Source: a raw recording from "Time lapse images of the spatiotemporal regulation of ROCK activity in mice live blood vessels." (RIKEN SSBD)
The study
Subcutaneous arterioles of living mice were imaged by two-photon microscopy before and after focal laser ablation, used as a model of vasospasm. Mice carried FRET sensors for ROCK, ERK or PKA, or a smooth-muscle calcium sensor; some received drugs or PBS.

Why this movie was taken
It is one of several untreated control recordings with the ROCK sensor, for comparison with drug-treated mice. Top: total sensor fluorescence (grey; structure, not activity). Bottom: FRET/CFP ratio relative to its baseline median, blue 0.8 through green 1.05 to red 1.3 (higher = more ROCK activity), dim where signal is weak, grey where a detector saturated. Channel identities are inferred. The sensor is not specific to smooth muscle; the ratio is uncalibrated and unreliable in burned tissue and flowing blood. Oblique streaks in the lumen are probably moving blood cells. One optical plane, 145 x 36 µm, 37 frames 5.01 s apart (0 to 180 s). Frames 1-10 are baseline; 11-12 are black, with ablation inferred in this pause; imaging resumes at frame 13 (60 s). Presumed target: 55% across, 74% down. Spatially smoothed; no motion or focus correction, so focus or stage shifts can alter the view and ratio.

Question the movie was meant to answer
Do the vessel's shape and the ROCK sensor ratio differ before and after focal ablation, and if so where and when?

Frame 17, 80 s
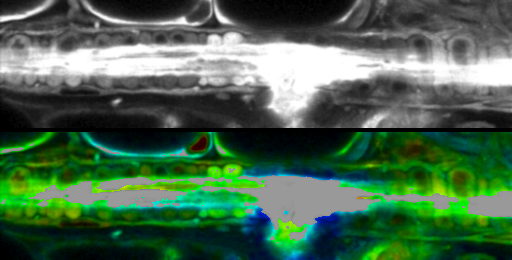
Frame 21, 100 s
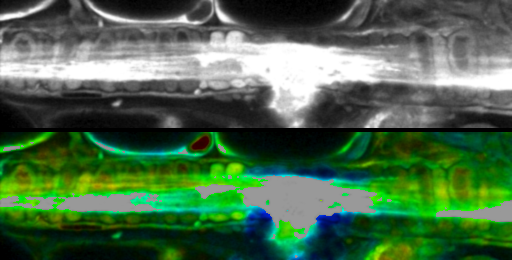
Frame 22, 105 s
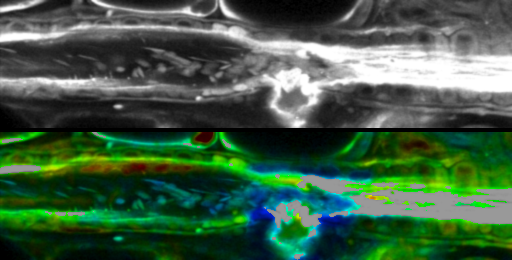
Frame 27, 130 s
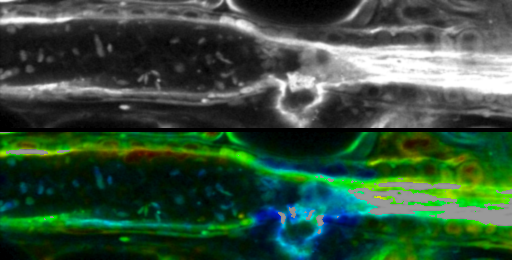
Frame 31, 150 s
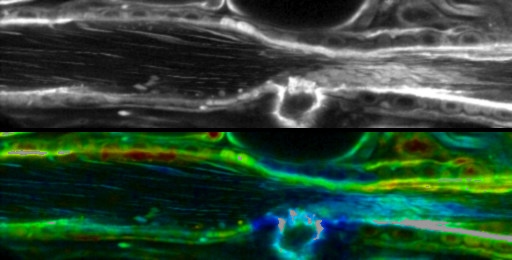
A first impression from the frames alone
Raised ROCK ratio appears after constriction and outlasts forced reopening: muscle may yield with its signal still on. Seen: the vessel is already tight at 60 s with little ratio change, readable muscle is clearly raised by 80 s, and the ratio stays raised when the left segment opens at 105 s and the right at 145-155 s. Known: ROCK maintains tone by inhibiting myosin phosphatase. Inference: pressure may break or overstretch attached crossbridges, or calcium may fall, while ROCK remains active. A slow sensor turn-off, stretch or plane effects, or a non-ROCK component could also explain the persistence.

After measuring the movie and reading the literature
Raised sensor ratio outlasts reopening, even under fasudil
After a laser wound the artery clamps shut at once, the ROCK sensor reading climbs over the next 20-40 seconds and stays up in three of four wall bands when the artery reopens, but a similar lasting rise is seen in one animal labelled as given a ROCK blocker and in nearby tissue outside the vessel, so this does not show muscle yielding while its contraction signal stays on.

The decisive tests, a dead sensor and calcium or pressure recorded with ROCK, cannot be run on these files. The one available test, whether the lasting rise disappears when ROCK is blocked, came out against the first reader: it does not, in 1 of 1 fasudil movie.

What is seen. The arteriole is already shut at 60 s, when its muscle still reads as before the wound (upper left 0.963 against 0.962-0.977). Over 20-40 s it climbs to about 1.05-1.10. The left segment opens at 105 s and the right at 150-155 s, and 3 of 4 wall bands stay at 1.03-1.10 to the end. The fourth, lower right, reads 1.00-1.05 after opening and 0.95 at the end.

One optical plane with no focus correction could produce part of this: cells outside the vessel dipped by 0.08 across the pause. It is a poor account of the whole, because the ratio climbs while the vessel holds one closed shape and upper-left brightness is steady. Smoothing, saturation and the hue scale limit exact values.

What is not shown. The signal need not belong to muscle or to ROCK. Interstitial cells outside this vessel rise to about 1.12. In the movie of the same date labelled fasudil, 3 of 3 tracked muscle bands rise by 0.08-0.10, the left bands continue to climb after that segment has opened, and all remain raised at 180 s. A strand outside that vessel goes from 0.93 to 1.14. The dose is unknown, and the fasudil rise is slightly smaller than here, so residual ROCK activity is possible.

Repeats are uneven. A raised ratio after reopening appears in 3 of 5 other movies, but strongly only with fasudil; two controls show it weakly, PBS does not, and one control reopens too little to score. Rise outside the vessel is clear in two of those five (fasudil and 200115_3b) and small or absent in three.

Best explanation, inferred: a slow, partly non-muscle wound response or a non-ROCK component, fading on its own schedule. Slow turn-off of real muscle ROCK is the main rival. Forced yielding of crossbridges is untested, and the right segment's renewed narrowing by 180 s speaks against simple exhaustion.

Nearest known: in rat caudal artery, ROCK-site phosphorylation lags contraction (PMC11959149, opened). What remains new is only a sensor rise that outlasts reopening in a living arteriole. The source paper was not found; Fig 2E presumably plots these time courses.

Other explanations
1. Real muscle ROCK activity, or the sensor's slow dephosphorylation, outlasts constriction while the muscle relaxes in the ordinary way. About 27%. For: delay and slow decay; the matched fasudil muscle rise is slightly smaller, as partial block would give; ROCK-site MYPT1 phosphorylation comes only in the tonic phase (PMC11959149). Against: most of the rise survives presumed ROCK block (1 of 1 movie); cells outside the vessel rise.

2. The reader's version, attached crossbridges yielding to pressure with ROCK on. About 3%. For: stagnant blood and left lumen wider than baseline (80 vs 62 px). Untested: pressure, force, calcium. Against: similar persistence under fasudil; the right segment narrows again by 180 s.

3. Plane, stretch, haze or intensity artefact as the whole cause. About 10%. For: cells in plane change at closure and opening; interstitial cells dip from 1.025 to 0.948 across the pause, so plane shifts move the ratio by 0.08; lower right is ROI-sensitive. Against: climb within one closed shape at steady muscle brightness.

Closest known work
Nearest: PMC11959149 (opened, passages): K+-depolarised rat caudal artery; ROCK-site MYPT1 phosphorylation rises only in the tonic phase. Same: the ROCK arm lags contraction. Differs: strips, no wound, no reopening. What is left as new: a sensor rise outlasting reopening in a living arteriole, not shown to be ROCK or muscle-specific.
PMC5183594 (opened, passages): sustained contraction of carotid strips by L-type channel opening; a Rho kinase inhibitor reduces force, and by title no calcium sensitisation is involved. Differs: agonist, no relaxation under raised ROCK.
PMC11548655 (opened, passages): single-colour ROCK FRET sensor with calcium-dependent activation in fibroblasts. Differs: cultured cells.
PMC9481242 (opened, passages): optogenetic arteriole constriction and return to baseline in vivo. Differs: no ROCK readout.
PMC4188025 (opened, passages): FRET calcium imaging in arteriole muscle of living mice. Differs: calcium, not ROCK.
PMC7383902 (opened, passages): biosensor intravital imaging review; no ROCK-sensor vessel data in the passages.
PMC4196583 (abstract only): in vivo cGMP FRET with vessel diameter; different signal.

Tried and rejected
My first fasudil wall figure (about 1.08-1.09) came from boxes that mixed in the brighter inner lining; the tracked muscle band gives 1.03-1.06, so 'equal or larger than control' was withdrawn. The dim lower strip is no longer used as main evidence because haze may contribute. Whole-field ratio falls from 1.049 to 0.992 between 100 and 165 s; this follows pixels changing from muscle to dim lumen, and three of four muscle bands do not drop like it. The red strip on the upper left is the bright inner lining, 1.07 already at 45 s, so it was not counted as muscle. The adipocyte-rim box was dropped because the rim leaves it. The fixed lower-right ROI overlapped tissue near the burn; the tracked one gave 1.00-1.05, and lower right stays uncertain. The peak-pair diameter proxy picked up cell outlines in control 191212_4a, so reopening there is by eye. The 190209_1a and PBS walls are grey-gated boxes, not muscle bands.

